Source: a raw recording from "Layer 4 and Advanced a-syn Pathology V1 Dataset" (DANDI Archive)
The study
Alpha-synuclein preformed fibrils, which seed Lewy-like aggregates, were injected into mouse primary visual cortex (V1), and neuronal calcium was imaged there in vivo: in layer 4 at 3-6 months after injection, and in a different mouse line at 11-13 months.

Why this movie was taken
It is one of many runs collected to follow V1 activity after injection, and was not chosen for what it shows. It is a spontaneous activity run, 5 months after injection, in live Scnn1a-Cre:GCaMP8s mouse 1270; the file does not say whether this mouse got fibrils or was a control. Two-photon imaging of GCaMP8s, a calcium indicator targeted mainly to layer 4 excitatory neurons, brighter when they fire; it does not label aggregates. Left: fluorescence, fixed contrast. Right: same field, rise above each pixel's 30th percentile in this clip, 0% (black) to +121% (white); fine speckle is noise and embossed edges are tissue motion. Clip 0-59.6 s, 150 frames, each averaging 4 raw frames taken at 10 per s (about 0.4 s per frame), so faster events are blurred; an excerpt of raw frames 216-815 of 3000. Rigidly aligned, smoothed and downsized. Scale not recorded; view may be rotated or mirrored.

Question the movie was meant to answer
Which neurons in this field change in brightness without a reported visual stimulus, when, and how are any changes arranged in space and time?

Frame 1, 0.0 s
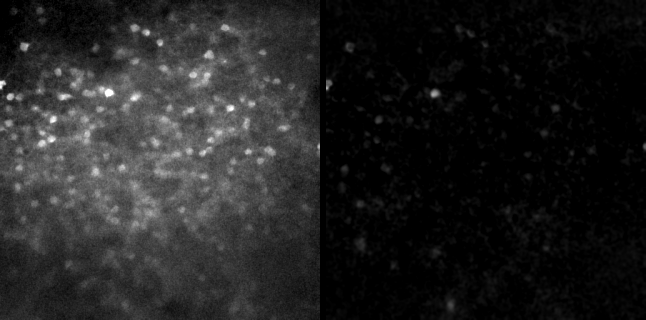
The field holds excitatory neurons of mouse V1, mostly layer 4 cells, which normally take thalamic input, excite one another through local recurrent synapses and pass activity on to layer 2/3. When such a neuron spikes, voltage-gated channels let calcium in; GCaMP8s binds it and brightens quickly, then dims as calcium is pumped out and buffered. Dozens of compact somata stand out against a diffuse haze, probably dendrites, axons and out-of-focus cells. Resting brightness mixes indicator level, focus and calcium, so a bright soma need not be firing, and the dim zones may be vessel shadow, uneven expression or tissue outside the focal plane.

With no reported stimulus, the run probes activity generated by recurrent circuitry, ongoing thalamic drive and behavioural state. Fibril-seeded alpha-synuclein could alter this by disturbing presynaptic release or excitability, but aggregates are unlabelled and this mouse's treatment is unknown.

At the start the network is mostly quiet, with sparse activity. One soma, also among the brightest in raw fluorescence, is clearly above its own baseline, consistent with recent spiking; a few scattered cells are weakly raised. Its immediate neighbours stay near baseline, so nothing suggests a shared population event at this moment.

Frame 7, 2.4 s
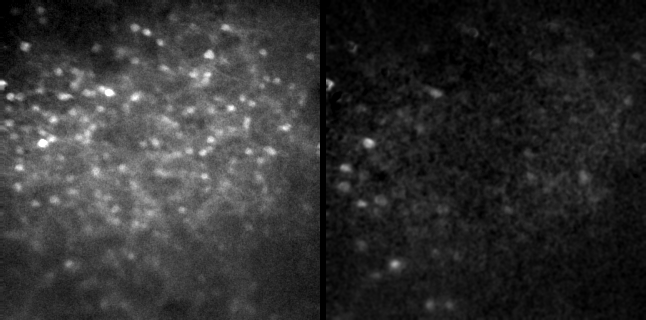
Activity passes from one small set of neurons to another. The soma active at the start stays raised to about 2.0 s, longer than a lone GCaMP8s transient normally lasts, so it probably kept spiking; a cell at the field's edge climbs to a peak over the same period. From 1.2 s a few cells near the first soma brighten weakly. Then, between 2.0 and 2.4 s, a loose cluster of about five neurons farther down that side lights up nearly together, while the two earlier cells dim. Shared thalamic or recurrent excitation could recruit such neighbours, but 0.4 s frames cannot show who drove whom.

At 2.4 s the haze between somata also rises across much of the field, and a soma in the lower dim zone appears abruptly. This may be neuropil activity from a broader state change, but embossed cell edges suggest the tissue moved, so a focal shift could contribute to the late gains and losses. The cluster is safer, since several members were already brightening at 2.0 s.

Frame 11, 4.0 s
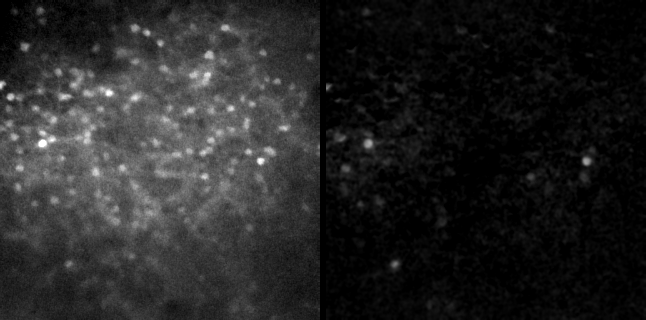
The network settles back toward sparse firing as the cluster dies away. Most of its members dim steadily between 2.4 and 4.0 s, and the haze fades with them. A decline spread over about a second would fit calcium clearance after a brief burst, with GCaMP8s unbinding and frame averaging stretching it. The soma in the lower dim zone stays raised for over a second before weakening, so its earlier appearance was more likely real spiking than a focal shift.

Across the field, one neuron fires strongly: weakly raised at 3.2 s, at about a third of its peak, it tops out at 3.6 s and is already dimmer at 4.0 s, a fast-rise, slower-fall calcium transient. A cell beside it was also weakly raised from 2.4 to 3.2 s, so the pair may share input, but this single sequence cannot show a connection.

The cluster's brightest soma dips at 3.6 s and recovers at 4.0 s, perhaps from renewed spiking, though tissue motion is visible in both frames.

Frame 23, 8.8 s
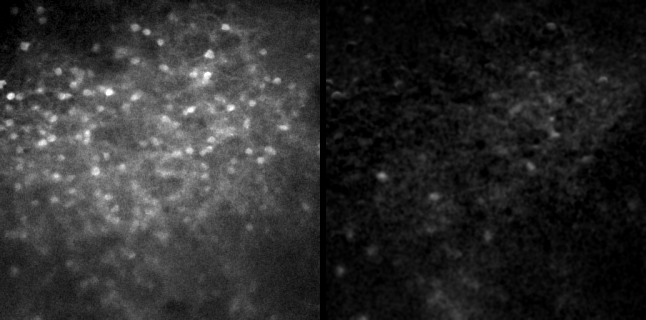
The network falls nearly silent, then re-engages. The early cluster's brightest soma holds out longest: it peaks again at 4.4 s, which suggests another burst, and fades by 5.6 s. The soma in the lower dim zone is still raised at 4.8 s, longer than one brief burst would usually leave it, so it probably fired repeatedly. By 5.6-6.4 s earlier active neurons are close to baseline and the haze has fallen everywhere. Local spiking and neuropil input probably lapsed together, although the fall is so even, dim zones included, that a focus or blood-volume change may add to it.

Activity returns in different cells. A neuron near the field's edge, faintly raised at 6.4 s, jumps to its peak at 6.8 s and is at about half that by 8.0 s. By then two well-separated neurons brighten, one already rising at 7.2 s; both are dimmer at 8.8 s. A few weaker cells in the lower field join from 7.2 s.

From 8.0 s the haze rises broadly, and by 8.8 s it outlasts the strongest somatic transients. Dendrites and axons may be receiving shared thalamic or recurrent input, perhaps with a change in arousal, while few somata fire strongly. Embossed edges at 8.8 s mean that a focal shift may contribute.

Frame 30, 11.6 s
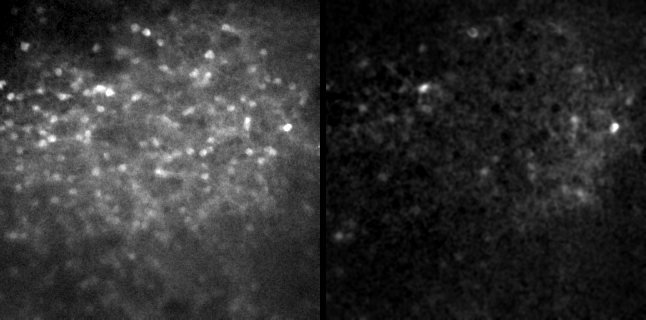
The network completes one bout of activity, lapses, and starts another with mostly different neurons. At 9.2 s several separated somata brighten within the raised haze, supporting real local activity over a focal shift alone. They are fading by 9.6 s, and by 10.4 s both somata and haze are near baseline, as if shared excitation had ebbed and calcium was being cleared, though tissue motion, strongest at 10.0 s, blurs the exact decline. This lapse is brief and shallower than the one near 6 s.

From 10.8 s a neuron near the field's edge climbs over three frames to become the brightest cell of this bout. GCaMP8s responds much faster than that, so this cell probably kept spiking or accelerated its firing. Nearby somata and the haze around them rise with it, more locally than at 8.8 s, suggesting shared thalamic or recurrent input to one patch. A distant neuron climbs over the same frames, about half raised at 11.2 s and strong at 11.6 s. Both may follow a common drive, but one parallel rise cannot establish that.

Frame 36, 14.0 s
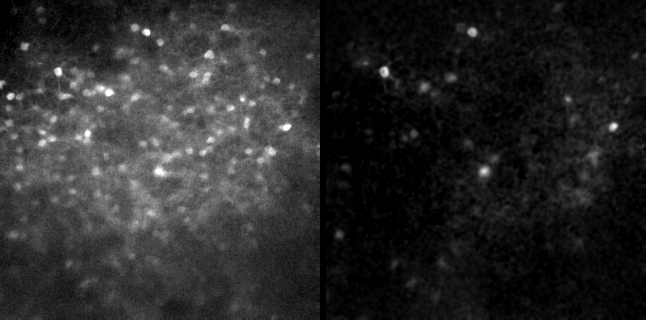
The network sustains its bout for over two seconds, with separate neurons joining at different times, and it then starts to wane. The edge neuron stays strongly raised through 13.6 s and is dimmer by 14.0 s, so it probably kept spiking; the surrounding patch of somata and haze fades with it. A central neuron, already rising at 11.6 s, climbs to its peak by about 12.8-13.2 s, while a weaker neighbour follows a similar course. The distant neuron persists, a cell beside it joins from 12.4 s, and both weaken after 13.2 s. A neuron beside the upper dim zone fires strongly too, from about 12.0 s and through 13.6 s. Such small neighbouring groups fit shared local or thalamic input, but nothing shows a wave passing between them.

At 14.0 s another neuron, at the border of that upper dim zone, brightens abruptly, along with a thin process, probably a dendrite. A burst raising calcium in both would explain this, though several unrelated cells change sharpness in the same frame, so a focal shift may contribute.

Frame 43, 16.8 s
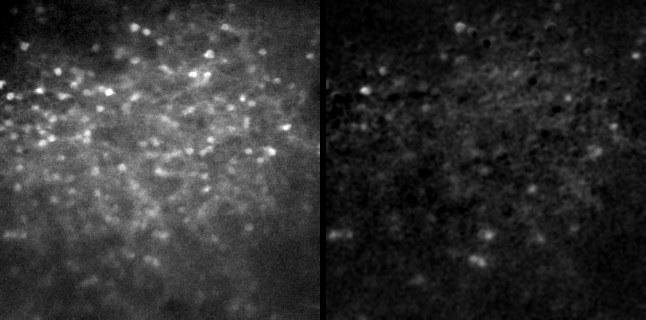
The network hands its activity to a new set of neurons as the earlier bout decays. The neuron at the upper dim-zone border peaks at 14.4 s with its thin process still raised, then dims smoothly until 16.8 s. That course supports a real burst over the focal shift I allowed for at 14.0 s, with calcium then being cleared, perhaps slowed by a few further spikes. The central neuron fades over the same seconds. A cell on the far side of the field peaks at 14.4-14.8 s and declines slowly, still above half its peak at 16.8 s, so it probably kept spiking at a lower rate.

Deeper in the lower field, one soma lights up at 15.2 s within a patch of raised haze, as does a neuron near the far edge. By 16.0 s the lower soma's close neighbours and a separate group at the edge are also active, and they stay raised to 16.8 s, probably under shared local or thalamic excitation. Another neuron, below the dim zone, climbs from 16.0 to 16.8 s.

At 16.8 s the haze is broad, and many somata within it stay near their own baseline and so look dark. That fits neuropil input rising while most cell bodies stay silent, with tissue motion only a minor contributor.

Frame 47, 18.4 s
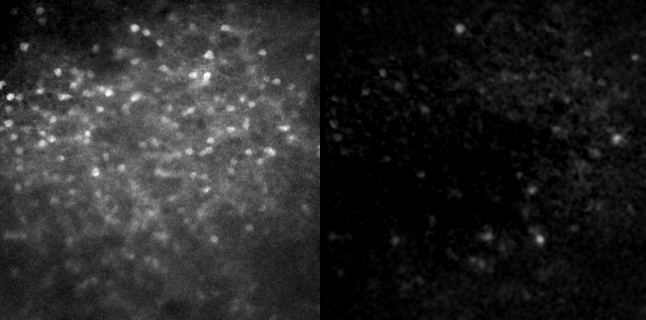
The network's activity contracts from a broad rise to one side of the field, then ebbs. By 17.6 s the haze has weakened centrally but strengthened in an oblique band on that side, where it is the strongest so far and several somata are raised too. A rise confined to one region is better explained by neuropil activity than by motion, perhaps from thalamic or recurrent input shared by neighbouring cells. The band fades by 18.4 s, and the central haze falls to baseline or below, consistent with a lapse in synaptic drive.

Individual neurons keep different timing. One beside the band peaks at about 17.6 s and then dims. Another, lower down, rises through 17.2 s, nearly doubles by 17.6 s and stays strong through 18.0 s, while a cell near the edge peaks at 18.0 s. Both outlast the haze, probably through continued spiking plus slow calcium clearance. The earlier lower-field groups decline. The neuron below the dim zone holds to 17.2 s and is nearly back to baseline by 18.4 s, whereas a cell at the upper dim-zone border peaks at 17.2 s and is still clearly raised when the interval ends.

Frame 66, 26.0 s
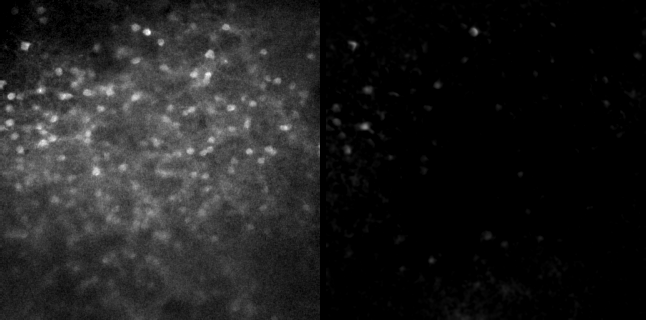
The network lapses almost completely, re-engages in scattered groups, then quiets again. By 19.2-19.6 s haze and somata are near or below baseline, apart from weak remnants, as expected if shared drive ebbed and calcium was cleared; the fall includes the dim zones, so a focus or blood-volume change may add to it. Haze returns briefly at 20.4 s, and by 20.8 s it has shrunk to a small patch around edge somata, with a separate neuron nearer the centre and several lower-field cells. These recurring local groupings fit shared thalamic or recurrent input.

A neuron at the opposite edge is strongly raised by 21.6-22.4 s, peaks at 23.2 s and is still raised at 24.8 s, so it probably fired repeatedly. Haze spreads from 23.2 s and is broadest at 24.0-24.4 s. Motion blurs 23.6 s, but the rise persists in sharper frames, which fits neuropil activity.

Close to that edge neuron, another brightens at 24.0 s together with a thin process, probably a dendrite, peaks at 25.2 s and is still among the strongest cells at 26.0 s, when the haze has collapsed. A neuron beside the upper dim zone, raised since 24.8 s, also persists, which supports real spiking. Other cells on that side are raised too, though their sharper outlines leave a focal shift possible.

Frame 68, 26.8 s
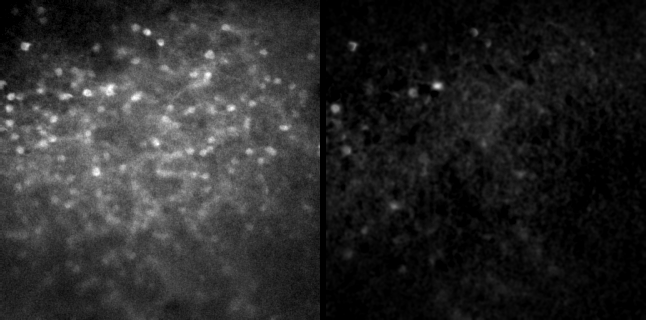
The network starts to re-engage from its brief lapse, with neuropil and a few somata rising together. The haze, near baseline at 26.0 s, lifts at 26.4 s and by 26.8 s is raised across the central field, probably as dendrites and axons receive renewed thalamic or recurrent input. It is still weak, and dark patches beside some somata at 26.8 s mean that a small tissue shift may add to it.

One neuron below the dim zone climbs in place over all three frames to become the strongest cell, and a nearby soma also brightens by 26.8 s. The stronger cell's steady rise fits repeated spiking better than motion alone, although a dark border beside it makes its exact size uncertain. A soma lower in the field also strengthens from 26.4 s. Meanwhile, two of the brightest neurons at 26.0 s fade, consistent with calcium clearance, so different cells carry the returning activity.

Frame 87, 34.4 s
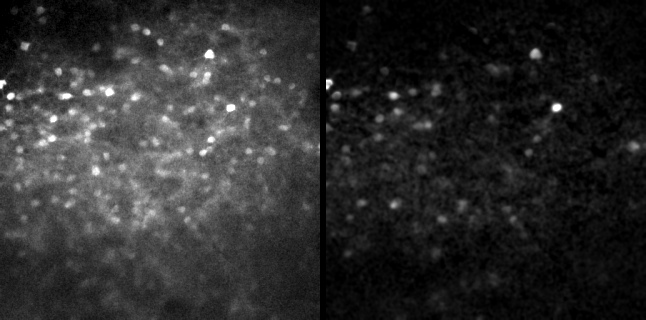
The network stays engaged for almost eight seconds through a relay of individual neurons rather than one population burst. The haze that rose at 26.8 s has shrunk by 28.0 s to a patch around a newly active central neuron. It returns at 29.6-30.8 s, strongest on the dim-zone side at 30.4 s, is low at 33.2 s and returns by 34.4 s, so somatic firing does not simply follow neuropil activity.

Below the dim zone, the neuron that led at 26.8 s fades after 30.4 s. Its neighbour peaks near then, and the next cell in the row climbs to a peak near 33.2 s. Staggered recruitment by shared input is as likely as cell-to-cell spread. A lower neuron stays raised throughout, far longer than a single GCaMP8s transient, so it probably fired repeatedly, while a close pair active at 28.0 s slowly decays.

On the opposite side, one neuron is dim at 31.6 s, jumps to the display's ceiling by 32.4 s with a thin process, and stays there through 34.4 s, probably firing a sustained burst. A second, on the upper side, climbs from 32.0 s to a peak at 33.6 s as thin processes, probably dendrites, brighten around it, and is fading by 34.4 s. An edge cell climbs stepwise from 32.8 to 34.4 s, more like repeated spiking than a single tissue shift.

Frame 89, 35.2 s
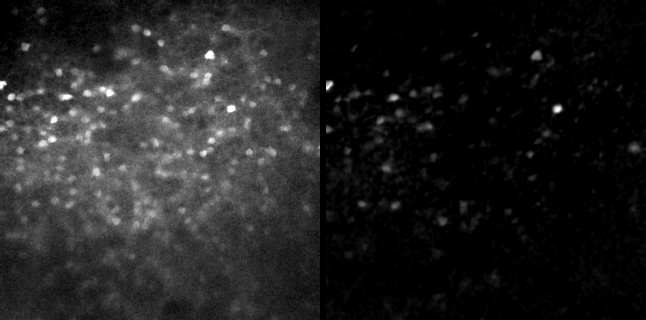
The network lapses again as neuropil activity drops out faster than activity in the somata. The haze, raised at 34.4 s, thins at 34.8 s and is at or below baseline over most of the field by 35.2 s, probably because thalamic or recurrent drive to dendrites and axons ebbed. Small streaks and shifted cell outlines at 35.2 s mean that tissue motion may exaggerate the fall.

Most active somata dim without going silent, including the lower-field cells and the upper-side neuron that peaked at 33.6 s, as expected if spiking slows while calcium is cleared. The strongest neuron stays well above its baseline, so it has probably kept firing for nearly three seconds. The edge cell that climbed to 34.4 s dims with the others but stays strongly raised, a smooth rise and fall that fits spiking. One soma between the row below the dim zone and the lower-field group brightens only at 35.2 s, too briefly to separate spiking from motion.

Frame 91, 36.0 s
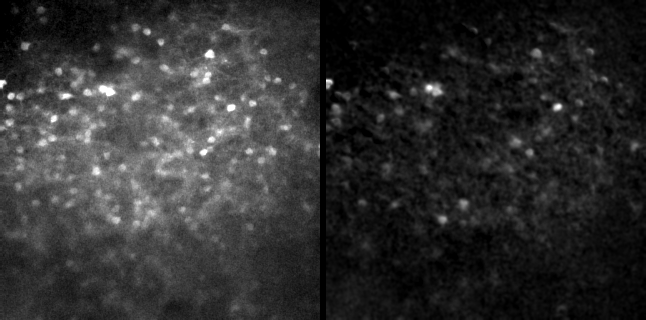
The network re-engages within a second of its lapse, with neuropil and a few somata recovering together. The haze, near or below baseline at 35.2 s, lifts at 35.6 s and spreads across much of the field by 36.0 s, probably as dendrites and axons receive renewed thalamic or recurrent input. Embossed edges and slightly displaced somata at 36.0 s mean that motion may add to it.

Below the dim zone, two adjoining neurons climb together over all three frames and become one of the strongest signals. That stepwise rise fits spiking under shared input, though frames this slow cannot show whether one excites the other. Two close neurons in the lower field also strengthen, while a central soma brightens clearly only at 36.0 s, so motion remains possible there. The previously strongest neuron stays raised throughout, probably through continued firing, whereas several cells on the dim-zone side fade, so the new bout again draws on a partly different set.

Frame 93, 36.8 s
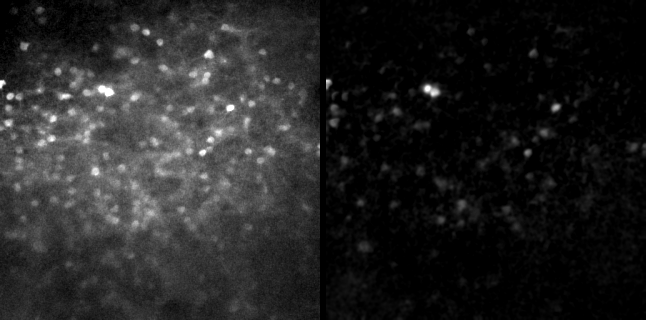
The network's re-engagement ends within a second: neuropil activity drops out while one pair of neighbours stays strongly active. The haze thins at 36.4 s and is near baseline across most of the field by 36.8 s, probably because shared synaptic drive ebbs again. The embossing seen at 36.0 s has largely gone and somata sit slightly displaced, so some of the earlier rise and this fall may come from tissue motion.

The adjoining pair below the dim zone strengthens further at 36.4 s and holds through 36.8 s as the haze falls. Such persistence fits continued spiking in both cells, though their overlapping signals could mix. The long-active neuron on the opposite side dims stepwise but remains raised, probably firing less as calcium is cleared. The central soma and the two lower-field neurons also fade, while a soma near the central one stays raised, so cells leave the bout at different times.

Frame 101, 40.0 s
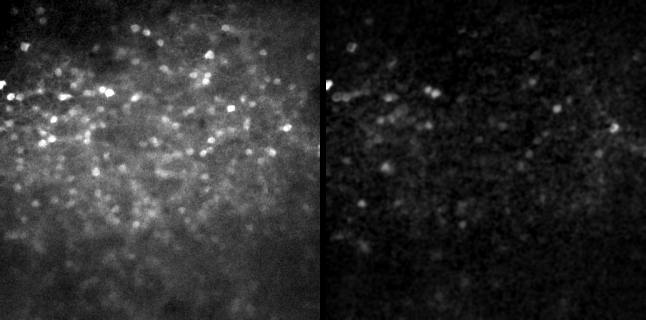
The network stays in a sparse state, with firing moving between individual neurons while shared drive waxes and wanes. The haze rises at 37.2 s, ebbs unevenly to a low at 39.2 s and returns by 39.6-40.0 s, first on the dim-zone side, yet no population burst follows.

The adjoining pair below the dim zone stays strong through 38.4 s, then dims stepwise to 40.0 s, as expected if spiking slows and calcium is cleared. Both members reach the display's ceiling early in this period, so their relative strength cannot be read, and their parallel decline fits common input as well as overlap of their signals. The edge cell stays strongly raised throughout, probably through repeated spiking.

Other cells follow their own courses. A lower-field soma peaks near 37.6-38.0 s and decays, and a neuron on the opposite side peaks at 38.4 s and fades. One below the pair strengthens gradually from 38.4 to 40.0 s, probably through repeated spiking. Near the far edge, a neuron brightens abruptly at 40.0 s, with faint haze around it. This looks like a new burst, but horizontal streaks elsewhere indicate motion, so it needs later frames to confirm.

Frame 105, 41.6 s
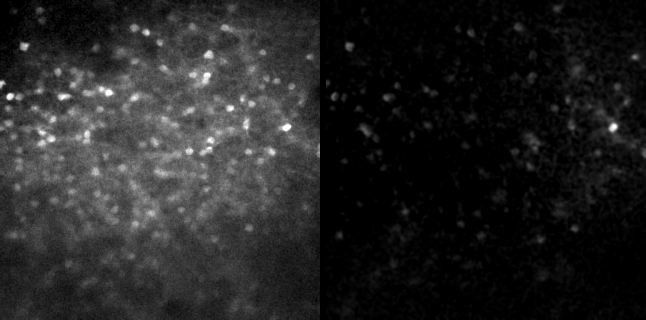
The network shifts its activity from the dim-zone side to a patch near the far edge, as local drive ebbs in one region and builds in the other. The far-edge neuron that brightened at 40.0 s strengthens by 40.4-40.8 s and stays strong through 41.6 s. This confirms the burst I left open, and its length suggests repeated spiking. Haze in its patch rose in the same frame as the neuron, at 40.0 s, dips at 40.8 s and is raised again at 41.2-41.6 s along with weaker somata, probably from shared thalamic or recurrent input. At 0.4 s per frame neither is seen to lead, but the neuron holds steady while the haze dips.

On the other side, the edge cell, the adjoining pair and the neuron below them decline over about a second, as expected when spiking slows and calcium is cleared. A small group there brightens from 40.4 s, peaks at about 41.2 s and weakens, so recruitment continues briefly. Haze on this side falls to or below baseline by 41.6 s, though motion at 40.8 s and altered soma outlines mean that a focal shift may deepen the fall.

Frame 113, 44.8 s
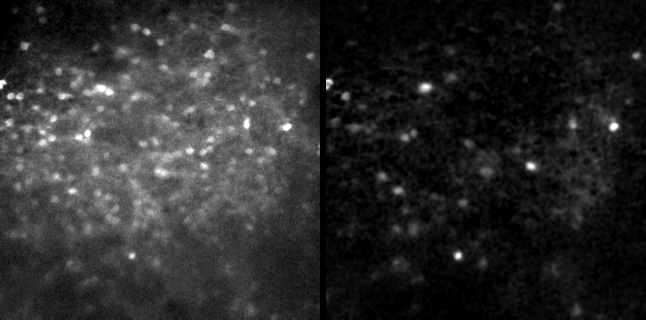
The network lapses and then re-engages, with a few neurons leading and neuropil activity following. The haze falls to or below baseline over most of the field by 42.8 s, probably as shared synaptic drive ebbs, although a faint lower-field patch appears at 42.0 s. Within and beside that patch, several somata are raised by 42.8 s. One becomes strongly active at 42.4 s and stays so through 44.8 s, too long for one brief burst, so it probably kept spiking.

A neuron between this group and the far edge climbs stepwise from 42.8 to 44.0 s and then holds, consistent with repeated firing. The far-edge neuron dims at 42.8 s but strengthens again, as if its spiking slowed and resumed. Haze returns on its side from 43.6 s and spreads by 44.8 s, probably through renewed thalamic or recurrent input, though these somata were active first. At the dim-zone border, a weakly raised neuron jumps at 44.8 s, which fits a new burst; an abrupt edge soma could partly reflect motion.

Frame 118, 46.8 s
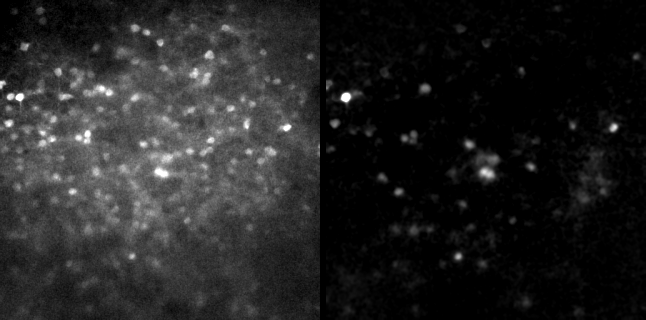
The network's bout narrows from broad neuropil activity to a few local groups. The haze fades after 45.2 s and is near or below baseline across most of the field by 46.8 s, probably as shared synaptic drive ebbs, yet a patch below the far-edge neuron persists. Dendrites and axons there may still receive local or thalamic input.

Near the edge on the dim-zone side, a weakly raised neuron fires strongly from 45.2 s and stays bright through 46.8 s. A thin process, probably a dendrite, brightens with it from 45.6 s, supporting real, repeated spiking. The dim-zone-border neuron declines smoothly from 45.2 s, which supports the burst suggested at 44.8 s.

In the centre, one neuron peaks at 45.2-45.6 s; two adjoining cells below it then jump at 46.0 s and hold, with nearby somata and haze raised. Shared input could recruit them in sequence without direct transmission. Meanwhile, the strong lower-field neuron and the one toward the far edge dim, as if spiking has slowed.

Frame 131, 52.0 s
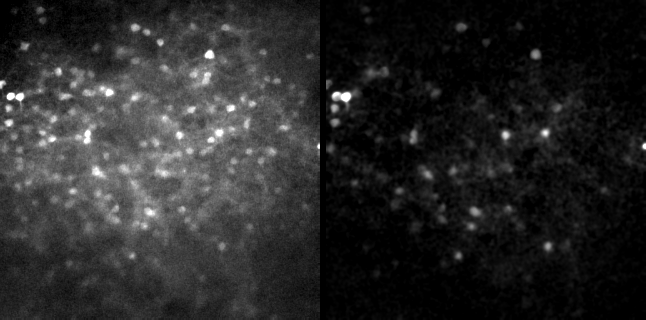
The network keeps up a relay of individual bursts while neuropil activity comes and goes. The haze around the central pair spreads at 47.6 s and contracts by 48.4 s; a patch on the edge side rises at 49.6-50.0 s, and haze is near baseline by 50.4 s. The central pair and the far-edge patch fade over these seconds, as expected when shared drive ebbs. A neuron near the edge peaks at 48.8 s, and two in the lower field at 49.6 s.

The upper-side neuron fires its strongest burst. Its soma jumps at 49.6 s, and several thin processes, probably dendrites, radiate from it, as some did near 33.6 s. They are brightest at 50.0 s, when the soma reaches the display's ceiling, and lose about three quarters of their signal by 50.8 s while the soma is still close to that ceiling; it then dims to 52.0 s. Spikes propagating back into dendrites would explain this, since calcium typically clears faster in thin processes than in a soma.

The edge neuron active since 45.2 s stays at or near the ceiling, so it probably kept firing; its adjoining neighbour, quiet at 50.8 s, climbs over three frames to a strong signal at 52.0 s. Weak haze and several scattered somata also return by then, suggesting renewed input.

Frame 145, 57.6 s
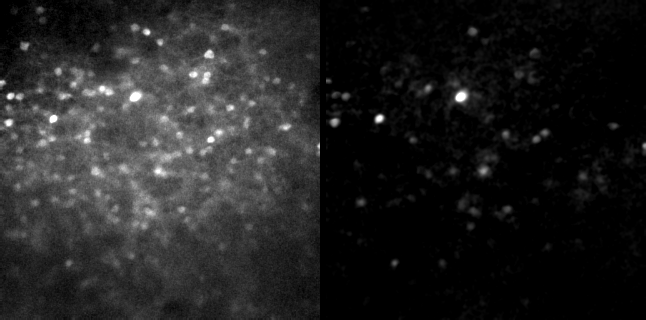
The network passes its strongest activity from the edge pair to two separated neurons that appear to share their timing. One edge-pair member dims from 54.4 s, while the other stays bright to about 55.2 s and then falls, as expected when spiking slows and calcium is cleared. Below the dim zone, one neuron and another nearer the edge are partly raised at 54.0 s and jump to the display's ceiling together at 54.4 s. Both dip at 56.8-57.2 s and brighten again by 57.6 s, suggesting two bouts of spiking. Their matched rise, fall and recovery fits common input better than chance overlap, though two cycles cannot show a connection. As they dip, another set peaks at 56.8 s: a neuron near the edge, a far-side group and the central neuron. The dip may therefore mark a handover between groups, although a focal shift might deepen it.

Neuropil activity moves separately: haze is raised on the edge side at 54.0 s, broadens at 54.8 s, and by 56.8 s forms an oblique patch from the centre toward the far side, around the central neuron. By 57.6 s the haze has largely collapsed while this soma stays raised, probably because local synaptic drive ebbed before somatic calcium cleared.

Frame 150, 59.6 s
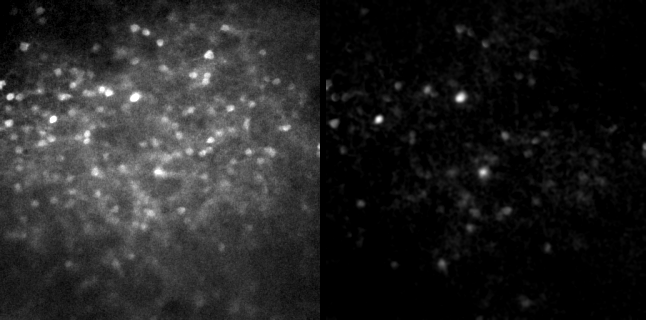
The network falls nearly silent and then starts to re-engage as the clip ends. By 58.4-58.8 s the haze is at or below baseline almost everywhere and most weakly raised somata have faded, probably because shared synaptic drive ebbed while calcium was cleared.

The two separated neurons that fired together stay strong through 58.4 s, then dim in parallel to 59.6 s while remaining raised. Their matched decline adds to the case for shared input, although similar calcium clearance after bursts would look much the same. A faint neighbour of the stronger one peaks around 58.0-58.4 s and fades, perhaps a brief response of its own.

The central neuron dims to 58.8 s, as expected from clearance, but rises again at 59.2-59.6 s, suggesting renewed spiking. Haze around it and toward the far side returns at 59.2 s and spreads weakly by 59.6 s, while a lower-field soma strengthens. This fits renewed thalamic or recurrent drive, but the clip ends before a full bout can be confirmed.

